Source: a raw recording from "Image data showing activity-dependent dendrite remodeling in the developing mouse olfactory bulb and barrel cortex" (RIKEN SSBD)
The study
Two-photon calcium imaging of the mouse olfactory bulb in the first postnatal week, when mitral cells prune their primary dendrites to a single glomerulus. The collection includes recordings without stimulus and amyl acetate trials in control pups and pups whose sensory neurons express tetanus toxin light chain.

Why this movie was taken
It is an in vivo odour trial in a control P6 pup without the toxin. Mitral/tufted cells express GCaMP6f (brighter when calcium rises); the glomerular layer is inferred. Amyl acetate was given for some tens of seconds (1/1000 or 1 in 100; sources differ), at unrecorded times, so no event can be tied to it. Wakefulness is not recorded. Top: fluorescence, grey. Bottom: dF/F of the same field, black (0 or less) through purple and orange to pale yellow (1.2 or more), against a running 120 s median, so slow changes are reduced. The strip is 509 x 16 µm (0.663 µm per pixel), too thin for whole glomeruli. 583 frames, 1.029 s apart, each the mean of 32 scans, cover 0-600 s. Motion and bleaching are uncorrected; movement and focus drift alter both panels, and fine speckle is noise.

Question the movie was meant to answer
Does calcium signal change along this strip during the trial, and if so where, when and how synchronously?

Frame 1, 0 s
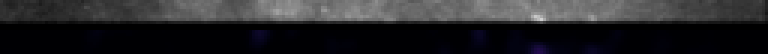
The mitral and tufted cells in this strip are the output neurons of the olfactory bulb. Each receives glutamate from sensory axons in the glomeruli, and its spikes and dendritic depolarisation let calcium in, which GCaMP6f reports as brighter fluorescence, lasting longer than the spikes themselves. At P6 many of these cells are still reducing several primary dendrites to one, and work in neonatal bulbs shows that they also fire in spontaneous, partly synchronous bouts that help guide this pruning. Because this pup's sensory neurons can release transmitter, calcium could rise through odour input or through activity generated within the bulb. The trial asks which parts of the strip rise, and whether they rise together.

At the start the network looks quiet. Baseline fluorescence is uneven, with broad brighter stretches that probably reflect denser labelled dendritic tufts, perhaps glomerular neuropil, between dimmer zones. Two compact bright spots may be small processes or somata, but resting brightness alone does not show that they are active. The dF/F is near zero almost everywhere; the few faint patches, the clearest at the brightest spot, could be weak local calcium, noise or slight movement. No strip-wide event is under way.

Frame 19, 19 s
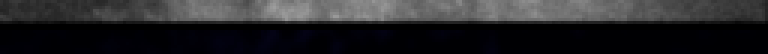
A local group of mitral/tufted processes has fired two brief calcium transients, so the quiet start has given way to patchy activity. In a dim stretch toward one end of the strip, a patch about 35-40 µm wide brightens for about 1 s at 6 s, then rises more strongly at 12 s, to a dF/F of roughly 0.4. It falls to about a third of that by 14 s and lingers faintly until about 17 s. The bright spots hold their positions during both rises, which argues against movement; the tissue begins to shift only during the weak tail. The patch is cut off by the strip's edge, so it is probably part of a larger dendritic tuft or glomerulus driven by a short burst of input or spiking. At 12 s a weaker rise appears about 130 µm away, with faint haze in the tissue between, while the opposite half of the strip stays flat. This hints at partial synchrony across one half of the strip. Odour-driven and spontaneous activity cannot be separated here.

By 19 s both compact spots have vanished as the surrounding texture shifts, so their steady early dF/F probably reflected tissue position or focus rather than calcium.

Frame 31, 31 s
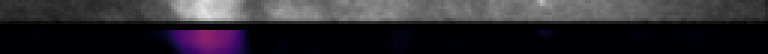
A compact group of mitral/tufted processes has fired together, producing the strongest transient so far. After about 10 s of quiet across the strip, this territory, about 50 µm wide, goes from flat at 30 s to a dF/F near 0.5 at 31 s. The whole width rises within a single step of about 1 s, too coarse to show any spread. Such a step suits a burst of spikes or glutamate release shared by many dendrites.

The active patch fills an already bright stretch and stops at the dim gap beside it, while the bright neuropil across that gap stays at baseline. Its rounded outline, cut by the strip's edge, suggests part of one glomerular tuft, probably coupled internally by shared input and gap junctions. Neighbouring textures hold still, so movement is unlikely. Activity is synchronous within this unit, not across the strip.

From 14 to 31 s the tissue slides about 10 µm along the strip and several micrometres across it. A compact spot then enters at 21 s from the edge opposite the one where the first spots left, so it is probably a different process carried into view, and displacement explains why spots come and go.

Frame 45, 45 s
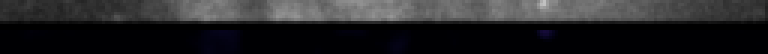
The glomerulus-like territory has completed one large, prolonged calcium transient. The rise at 31 s was only its onset: dF/F climbs past the 1.2 ceiling at 33 s, then falls to about 1.0 at 36 s and roughly halves every 2 s until it is nearly gone at 45 s. GCaMP6f usually decays faster than this after a brief spike burst, so the dendrites probably kept receiving input or firing while activity waned, or cleared calcium slowly. In other work, glutamate spillover and gap junctions sustain such shared mitral-cell depolarisations for a second or more.

The active territory stays about 50 µm wide even at its peak, so the signal grows within one unit rather than spreading as a wave. Two small patches about 60 and 125 µm away rise weakly at 33-36 s, beyond a gap that stays dim. This suggests weak co-activation more than scattered light, and softens the earlier view that neighbours stayed silent. Odour could have driven this, but so could spontaneous activity.

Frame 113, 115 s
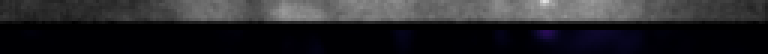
Two other mitral/tufted territories fire in turn while the glomerulus-like unit stays quiet. Mid-strip processes go first: a patch about 40 µm wide reaches a dF/F near 0.25 at 49 s, stays about 0.2 until 52 s and fades by about 56 s, with landmarks almost still. Processes in the dim stretch then fire a run of brief transients, about 0.17 at 88 s, 0.4 at 92 s across some 40 µm, and 0.2 at 94 s. Landmarks hold still through these peaks, so calcium influx explains them better than displacement; only the weak tail to 98 s overlaps a slide of about 10 µm.

Each signal is strongest where the strip cuts it off, the dim-stretch patch at one edge and the mid-strip patch at the other, so most of both tufts probably lies outside. Slow sideways drift may therefore decide which tuft is in view. At 92 s the mid-strip patch rises weakly with the dim stretch, about 130 µm away, as at 12 s, while the opposite half stays flat. Repeated pairing within the same second suggests shared input or local network drive.

At 115 s, the faint broad rise in the opposite half is one beat of a flicker recurring about every 3 s since about 105 s, which suits rhythmic tissue movement, perhaps breathing, better than calcium.

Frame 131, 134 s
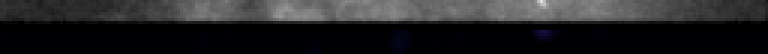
A mitral/tufted territory near the middle of the strip fires one strong, synchronous burst while its neighbours stay almost silent. Its processes are at baseline at 116 s, and by 118-119 s a patch about 45 µm wide has brightened together to a dF/F of roughly 0.5. The signal is strongest where the strip cuts the patch off, so these processes probably belong to a larger tuft sharing glutamate input and electrical coupling.

Calcium falls by more than half by 121 s, then leaves a weak tail until about 125 s. The main drop fits a brief burst followed by clearance. The tissue jitters by only 2-3 µm throughout, so movement may contribute to the tail, as could residual firing, but not to the main rise.

The bright neuropil beside it shows only faint haze at 119 s, and the glomerulus-like unit rises to about 0.1 by 121 s, so co-activation is at most weak. The roughly 3 s flicker in the opposite half continues until about 130 s without developing, and by 134 s the strip is quiet again. Odour and spontaneous drive remain indistinguishable.

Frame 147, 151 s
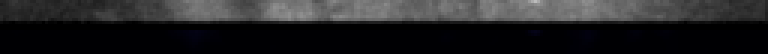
The mitral/tufted network stays quiet for these 17 s: no territory produces a transient like those at 31, 92 or 119 s, and dF/F is near zero almost everywhere. The mid-strip unit that burst at 119 s does not fire again, and no neighbour follows it, so that burst stayed local. Bursts here are thus separated by long pauses, probably because glomerular input or shared excitation rarely brings enough dendrites to fire together. Sparse spikes could still pass undetected. If odour was present now, it did not visibly recruit these units.

The only clear dF/F, at the compact spot, is probably not firing. The spot shifts about 4 µm along the strip at 142 s with neighbouring small landmarks, is lost at 145 s, and partly returns by 147-151 s, as expected if tissue carries a bright process or soma across the strip's edge. A faint haze beside it at 145 s arrives with this shift and fades, so calcium influx is not established.

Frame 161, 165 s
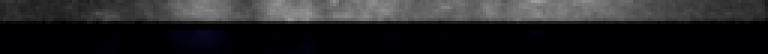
The glomerulus-like territory that fired at 31-33 s appears to fire again, ending the pause. Its processes are at baseline at 151 s, exceed the 1.2 dF/F ceiling by 153 s and remain near it at 156 s. The active core is again about 50 µm wide and bounded by the same dim gap, so this looks like a stable unit that shared glutamate input and electrical coupling can recruit as a whole.

Calcium then falls to roughly half its peak by 158 s, keeps roughly halving every 2 s and is nearly gone at 165 s. This repeats the first event's slow decay, perhaps reflecting waning input or slow clearance.

Faint rises about 60 and 120 µm away at 153-156 s also recur, strengthening the case for weak co-activation, though scatter or slight tissue shift may contribute. The compact spot dims at 156-158 s, but such movement cannot explain the main burst. Two events about 120 s apart do not establish a rhythm or an odour response.

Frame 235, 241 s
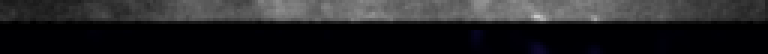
The large burst does not start a sustained active state in its own territory, but nearby mitral/tufted processes fire a loose cluster of weak, brief transients. The glomerulus-like unit is back at baseline by 166 s and shows no further clear activity to 241 s.

In the dim stretch beside it, processes flicker on at 172 s, then reach a dF/F of about 0.2 at 181-182 s and 186 s, with smaller rises at 179 and 189 s. Mid-strip processes about 130 µm away rise to about 0.1 at 181-182, 186 and 189 s, within the same second, while the opposite half of the strip stays flat. Landmarks stay within 1-2 µm from 175 to 191 s, so calcium influx explains these better than displacement. Repeated pairing suggests weak shared drive across neighbouring tufts, perhaps glutamate spreading between dendrites.

Another weak pair at 206-207 s comes as the tissue slides several micrometres, so its cause is less certain.

Two compact spots about 35 µm apart appear together at 177, 215 and 241 s and fade between. Small landmarks elsewhere change with them, so movement explains this better than synchronous firing. No odour response can be identified.

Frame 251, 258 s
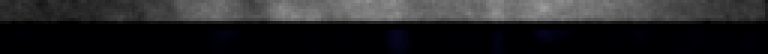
Two mitral/tufted territories brighten in staggered order, ending the quiet stretch. Processes in the dim stretch are flat at 246 s, stir weakly at 247 s, then reach a dF/F of about 0.35 at 249 s across a core about 40 µm wide. The landmarks hold still up to this peak, so calcium influx is the best explanation. The signal is nearly gone by 251 s, consistent with a brief burst followed by clearance.

About 135 µm away, near mid-strip, a second group shows only faint haze at 249 s but reaches nearly 0.2 at 253 s, while the dim stretch rises again to about 0.1. This signal fades by 255 s while the tissue stays displaced, so calcium is likelier than movement. From 250 to 257 s, however, the tissue slides about 10 µm along the strip, carrying the dim-stretch tuft out at one edge and bringing more of the mid-strip tuft in at the other. The apparent order may therefore reflect which tuft the strip samples rather than delayed recruitment. The pairing again favours shared drive. No travelling wave is visible, and neither odour nor spontaneous drive can be assigned.

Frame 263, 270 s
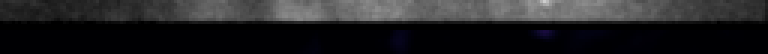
A mitral/tufted group near mid-strip fires a weak, brief, synchronous burst, then the network falls quiet. Its processes are at baseline at 258 s, brighten together across about 50 µm at 260 s, with dF/F about 0.15, and are back near baseline by 262 s. The small landmarks shifted at 260 s stay shifted at 262 s while this signal disappears, so calcium influx is likelier than movement. The fast return suggests a few spikes or a short glutamate pulse, without the sustained drive of the bursts at 31 and 153 s.

Mid-strip processes also rose at 119 and 253 s, so this may be the same excitable unit. Only a faint one-second rise at 259 s appears in the dim stretch. Most of that tuft has now slid out of the strip, however, so the lack of a strong partner says little about shared drive. A narrow faint band at the patch's edge persists throughout and is probably displaced tissue, as is the compact spot returning at 268-270 s. Odour and spontaneous drive remain inseparable.

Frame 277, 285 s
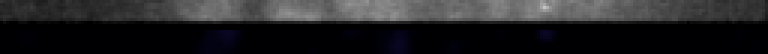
The same glomerulus-like territory appears to fire a third large, synchronous burst. Its mitral/tufted processes are at baseline at 270 s, reach a dF/F near 1.0 across about 50 µm by 272 s, and exceed 1.2 in the core at 275 s. The still-rising calcium suggests input or firing lasting beyond the first step. It then roughly halves every 2 s and is nearly gone by 285 s, repeating the earlier decay and stopping at the same dim gap.

Its peaks, near 33, 153-156 and 275 s, are about 120 s apart. This regularity now makes a recurring drive, whether repeated odour delivery or slow intrinsic excitability, worth considering, but three events cannot separate these.

Faint rises about 65 and 125 µm away again peak at 275 s. Both sites were already faint at 270 s, and the compact spot shifts inward at 272-275 s, so movement may contribute and co-activation remains tentative.

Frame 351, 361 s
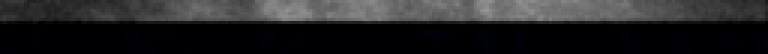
After the third large burst, mid-strip mitral/tufted processes fire a strong local burst of their own, so the network is not silent. They flash to a dF/F near 0.2 at 295 s, return to baseline, then jump to about 0.45 at 298 s across some 45 µm. The signal halves within about 1 s and is gone by 303 s. Landmarks shift by only 1-2 µm, so calcium influx is the best explanation, and the fast decay suits a brief shared spike burst rather than prolonged drive. Fainter haze reaches the neighbouring bright neuropil, while the opposite half stays flat.

At 316 s the dim stretch and mid-strip processes rise together to about 0.2, extending the earlier pairs within the same second. Weak mid-strip rises follow at 341-343 s and 354 s. At 343 and 355 s the glomerulus-like unit itself rises to about 0.1, so it also has weak activity away from its large bursts. The landmarks are nearly still for these last events.

At 310 s, the faint signals arise from displacement rather than firing: bright neuropil borders slide several micrometres, producing dF/F at their leading edges, while two compact spots reach the strip's edge together. No large burst of the glomerulus-like unit occurs, and no odour drive can be identified.

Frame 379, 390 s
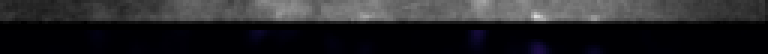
The mitral/tufted network stays quiet: no territory rises as a unit between 361 and 390 s. The glomerulus-like unit remains at baseline throughout, so neither a large burst nor a clear brief one occurs. Its pause between large bursts therefore continues, and the earlier 120 s spacing would put the next onset near 391-392 s, just after this interval.

The faint dF/F signals fit tissue displacement better than firing. The two compact spots return together by 366 s and stay through 390 s, along with a narrow band at a neuropil border, far longer than the earlier transients. The brighter spot lies at the end of a faint oblique line, so it may be part of a dendrite moved into view. A third tiny spot, in the dim stretch toward one end, is bright at 366 s and gone by 375 s. It appears with the same shift, so local calcium is not established.

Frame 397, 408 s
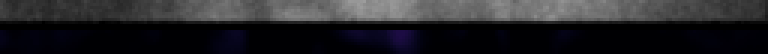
The glomerulus-like territory fires its fourth large burst almost exactly when the earlier spacing predicted. Its mitral/tufted processes go from baseline at 391 s to a dF/F near 1.0 by 393 s and about 1.1 at 394-396 s, across the same 50 µm or so and up to the same dim gap. Half-rises near 31.3, 151.4, 271.7 and 391.9 s are each 120 s apart to within half a second. Such precision suits a timed stimulus, possibly odour delivery, better than a slow intrinsic cycle, though no stimulus record confirms it. The slightly lower peak comes while the tissue is displaced several micrometres from its place in the earlier bursts, so the strip may cut less of the active tuft.

Calcium roughly halves by 399 s and is nearly gone by 404 s. The fading patch drifts past the gap's old position as other landmarks shift about 10 µm the same way, so this is moving tissue rather than a spreading wave. Neighbours about 55 and 115 µm away again rise faintly at the peak, favouring weak co-activation.

At 404-406 s mid-strip processes brighten together across about 50 µm, peaking near 0.3, probably in a brief burst. The weaker patch at 408 s may be residual calcium or displacement.

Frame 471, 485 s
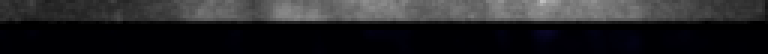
The glomerulus-like territory stays at baseline after its fourth large burst, while other mitral/tufted processes fire weakly. Mid-strip processes keep flickering to a dF/F of 0.15-0.2 until about 421 s, most clearly at 413 and 420 s. Each rise lasts about a second across the patch, so weak repeated firing is possible. The tissue is displaced here, however, and a flicker of about 3 s recurs in the opposite half, as at 105-130 s, so rhythmic movement may add to them.

A separate event begins in the dim stretch at 467 s. Its processes reach about 0.2 at 468-469 s, mid-strip processes about 130 µm away follow to nearly 0.15 at 470 s, and both fade by 475 s. The spacing recalls earlier pairs. The tissue slides about 10 µm over the same seconds, moving the dim-stretch tuft out of view and the mid-strip tuft in, so the order is unreliable and displacement may contribute.

At 459 s landmarks lie several micrometres the other way. The narrow dF/F bands at two neuropil borders and several compact spots appearing together then fit moving tissue, not synchronous firing. No event can be tied to odour.

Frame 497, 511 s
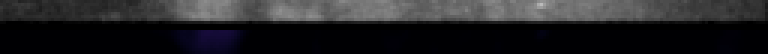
The glomerulus-like territory begins its fifth calcium rise, after separate mid-strip bursts. Mid-strip mitral/tufted processes, about 105 µm away, fire most strongly at 492 s, reaching a dF/F near 0.35 across some 45 µm and falling below half by 494 s. A weaker flicker of about 0.15 follows from 496 to 499 s. The signal is strongest at the strip's edge, and the tissue jitters by only 2-4 µm, so a brief shared burst with weaker after-firing is likely. The glomerulus-like unit shows only faint haze at 492-493 s, so the two are not clearly co-active.

The glomerulus-like processes are at baseline at 510 s, then brighten together at 511 s to about 0.1 across roughly 45 µm, stopping at the same dim gap while neighbouring landmarks barely move. Earlier bursts began near 31, 151, 271 and 392 s, so this onset again falls 120 s after the last, supporting a precisely recurring drive. The rise is still small, however, and could prove to be a weaker event; neighbours have not visibly joined. Odour drive remains unidentified.

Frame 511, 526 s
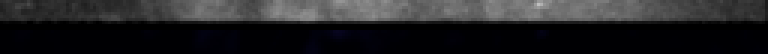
The glomerulus-like territory completes its fifth large, synchronous burst, so the weak signal at 511 s was its onset rather than a small separate event. Calcium in its mitral/tufted processes jumps to above a dF/F of 1.2 by 513 s and stays near that at 516 s. It then roughly halves at each step of about 2 s and is back at baseline by 526 s. The abrupt rise across about 50 µm suggests shared excitation that recruits the whole tuft, followed by waning drive and clearance. The bursts show no progressive lengthening, so this unit apparently recovers between them, though peaks above the display ceiling cannot be compared in size.

Landmarks barely move, and the same dim gap bounds the signal. The four intervals between half-rises all fall within 120.1-120.4 s. A spontaneous cycle would have to be unusually regular to do this, so an external timer, such as repeated odour delivery, is the likelier drive; without stimulus times it remains an inference. Very faint rises appear on both sides at 513-516 s, including haze in the dim stretch; weak co-activation or scattered light could explain them.

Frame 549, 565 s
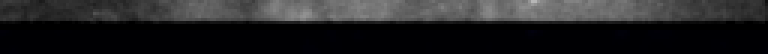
Mitral/tufted processes in two neighbouring territories rise together, then fire only weakly. At 534 s the dim stretch and the mid-strip patch, about 130 µm apart, both jump from baseline to a dF/F of about 0.2 within one second and mostly fade by the next. The tissue slides about 5 µm in the same moments, so movement could contribute. Yet the brightening disappears while the displacement persists, and the opposite half changes little, which favours a brief shared calcium event, perhaps accompanying a movement of the pup. The dim stretch then flickers to 0.1-0.15 at 538-541 s.

Mid-strip processes rise again weakly at 545 s and 552 s, to little more than 0.1 across some 45 µm, and are flat by 554 s. A fainter rise in the dim stretch accompanies the second, with landmarks almost still. These repeats strengthen the case for loosely shared drive.

The narrow bands at neuropil borders at 539 s instead come from the tissue shift. The glomerulus-like unit shows no burst, as its 120 s interval predicts; the next would fall after the movie ends.

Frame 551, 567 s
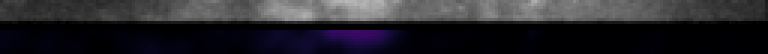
Mid-strip mitral/tufted processes start another shared burst about 15 s after their weak event at 552 s. They are at baseline at 565 s, barely raised at 566 s, and at a dF/F of about 0.25 across some 45 µm by 567 s. The whole width brightens in both panels at once, as expected if glutamate input or coupled firing depolarises many dendrites together. As in earlier mid-strip bursts, the signal is strongest at the strip's edge, so most of this tuft probably lies outside.

The glomerulus-like unit stays near baseline. The mid-strip unit fires at irregular intervals, unlike that unit's 120 s cycle, so the two probably have at least partly separate drive. Faint haze covers the adjacent bright neuropil and the dim stretch about 140 µm away at the same second, while the opposite half of the strip does not change. Landmarks stay in place from 564 to 567 s, and a focus change would be expected to alter more than one half, so weak co-activation or scattered light from the burst is likelier.

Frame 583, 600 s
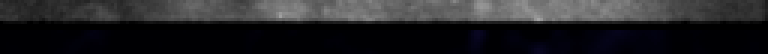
Mid-strip mitral/tufted processes fire a last, weaker burst before the movie ends. The burst at 567 s loses most of its signal within 1-2 s and is gone by about 572 s, so calcium clears quickly, without the prolonged decay of the glomerulus-like unit. After quiet at 578-587 s, the same 45 µm or so brightens from 588 s to a dF/F near 0.2 at 590 s, joined briefly by the dim stretch at about 0.1, and is flat by 592 s. The rise begins while landmarks are still, favouring calcium, but its peak coincides with a slide of about 4 µm that continues to 593 s. A movement contribution is therefore possible, as is firing linked to movement of the pup. Shared events near 552, 567 and 589 s show recurrent but irregular recruitment.

At 595-600 s, narrow border signals and compact spots appear with the neuropil landmarks displaced about 6 µm, which fits displacement.

The glomerulus-like unit shows no burst, as its 120 s spacing predicts. Across the trial, large bursts stayed local, weaker events were often shared by neighbouring territories in one half of the strip, and none was strip-wide; no event can be firmly assigned to odour.

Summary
Mitral and tufted cells receive glutamate from sensory axons within glomeruli. Spikes and dendritic depolarisation admit calcium, which GCaMP6f reports. In this strip, activity came as brief transients between quiet periods, such as 20-30, 134-150 and 361-390 s.

One glomerulus-like territory, about 50 µm wide and bounded by a dim gap, fired five large bursts, peaking near 34, 154, 274, 395 and 515 s. Four exceeded the dF/F ceiling of 1.2 and one reached about 1.1. Each rose across its width within 1-3 s, then roughly halved every 2 s, probably through waning input and calcium clearance. Mid-strip processes fired weaker, irregular bursts, most clearly at 49-52, 119, 298, 406, 492 and 567 s, and processes in a dim stretch at 12, 92, 181-186, 249, 468 and 534 s. Shared glutamate input and electrical coupling probably synchronise each territory. The compact spots and border bands followed tissue movement.

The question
The movie answers this partly. Calcium clearly changes, in the five large bursts and in many smaller events that mostly rise while landmarks hold still; those at 206, 468, 534 and 589 s coincide with displacement and are less certain. Dendrites within a territory rise together at the 1 s frame interval, too coarse to order them. Between territories, synchrony is weak but real: weaker events tend to raise about half the strip, some 250 µm, within the same second, while the other half hardly changes. No strip-wide event or travelling wave appears. Scattered light from bursts just outside the strip could add to this haze. In other work, spontaneous activity is wave-like at P1-2 and glomerulus-specific from P3 (PMC11873734), which fits the local bursts. Odour-driven and spontaneous activity cannot be firmly separated without stimulus times.

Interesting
1. The large bursts recur at intervals of 120.1-120.4 s, while mid-strip bursts are irregular. The regularity is nearly certain. Such precision points to an external timer, most simply repeated odour delivery, although each burst lasts only about 10 s. In other work, glutamate input to mitral/tufted cells often adapts during an odour (PMC8059884). In three other trials of this pup, activity also tends to cluster at a fixed time in a 120 s cycle, though about 20 s later, a tentative match found after looking. Valve timestamps, no-odour recordings and toxin-expressing pups would test it.

2. The large bursts outlast the mid-strip ones: they stay near peak for about 3 s and halve every 2 s, whereas the 298 and 492 s bursts halve in about 1 s. Sustained input, glutamate spillover or slower clearance could explain this. The difference is moderately certain, but larger signals also stay detectable for longer. Faster imaging with electrical recording or glutamate sensors would help.

3. The dim stretch and mid-strip processes, about 130 µm apart, often rise within the same second (12, 92, 181, 316 and 534 s). They might share input, or be dendrites of cells not yet pruned to one glomerulus. Which one dominates follows slow tissue drift: each tuft is cut by an opposite edge of the strip, so apparent solo bursts and delays may be sampling effects. Confidence in the pairing is moderate, in its cause low. Wider-field, motion-corrected imaging, then sparse labelling to trace dendrites, would test this.

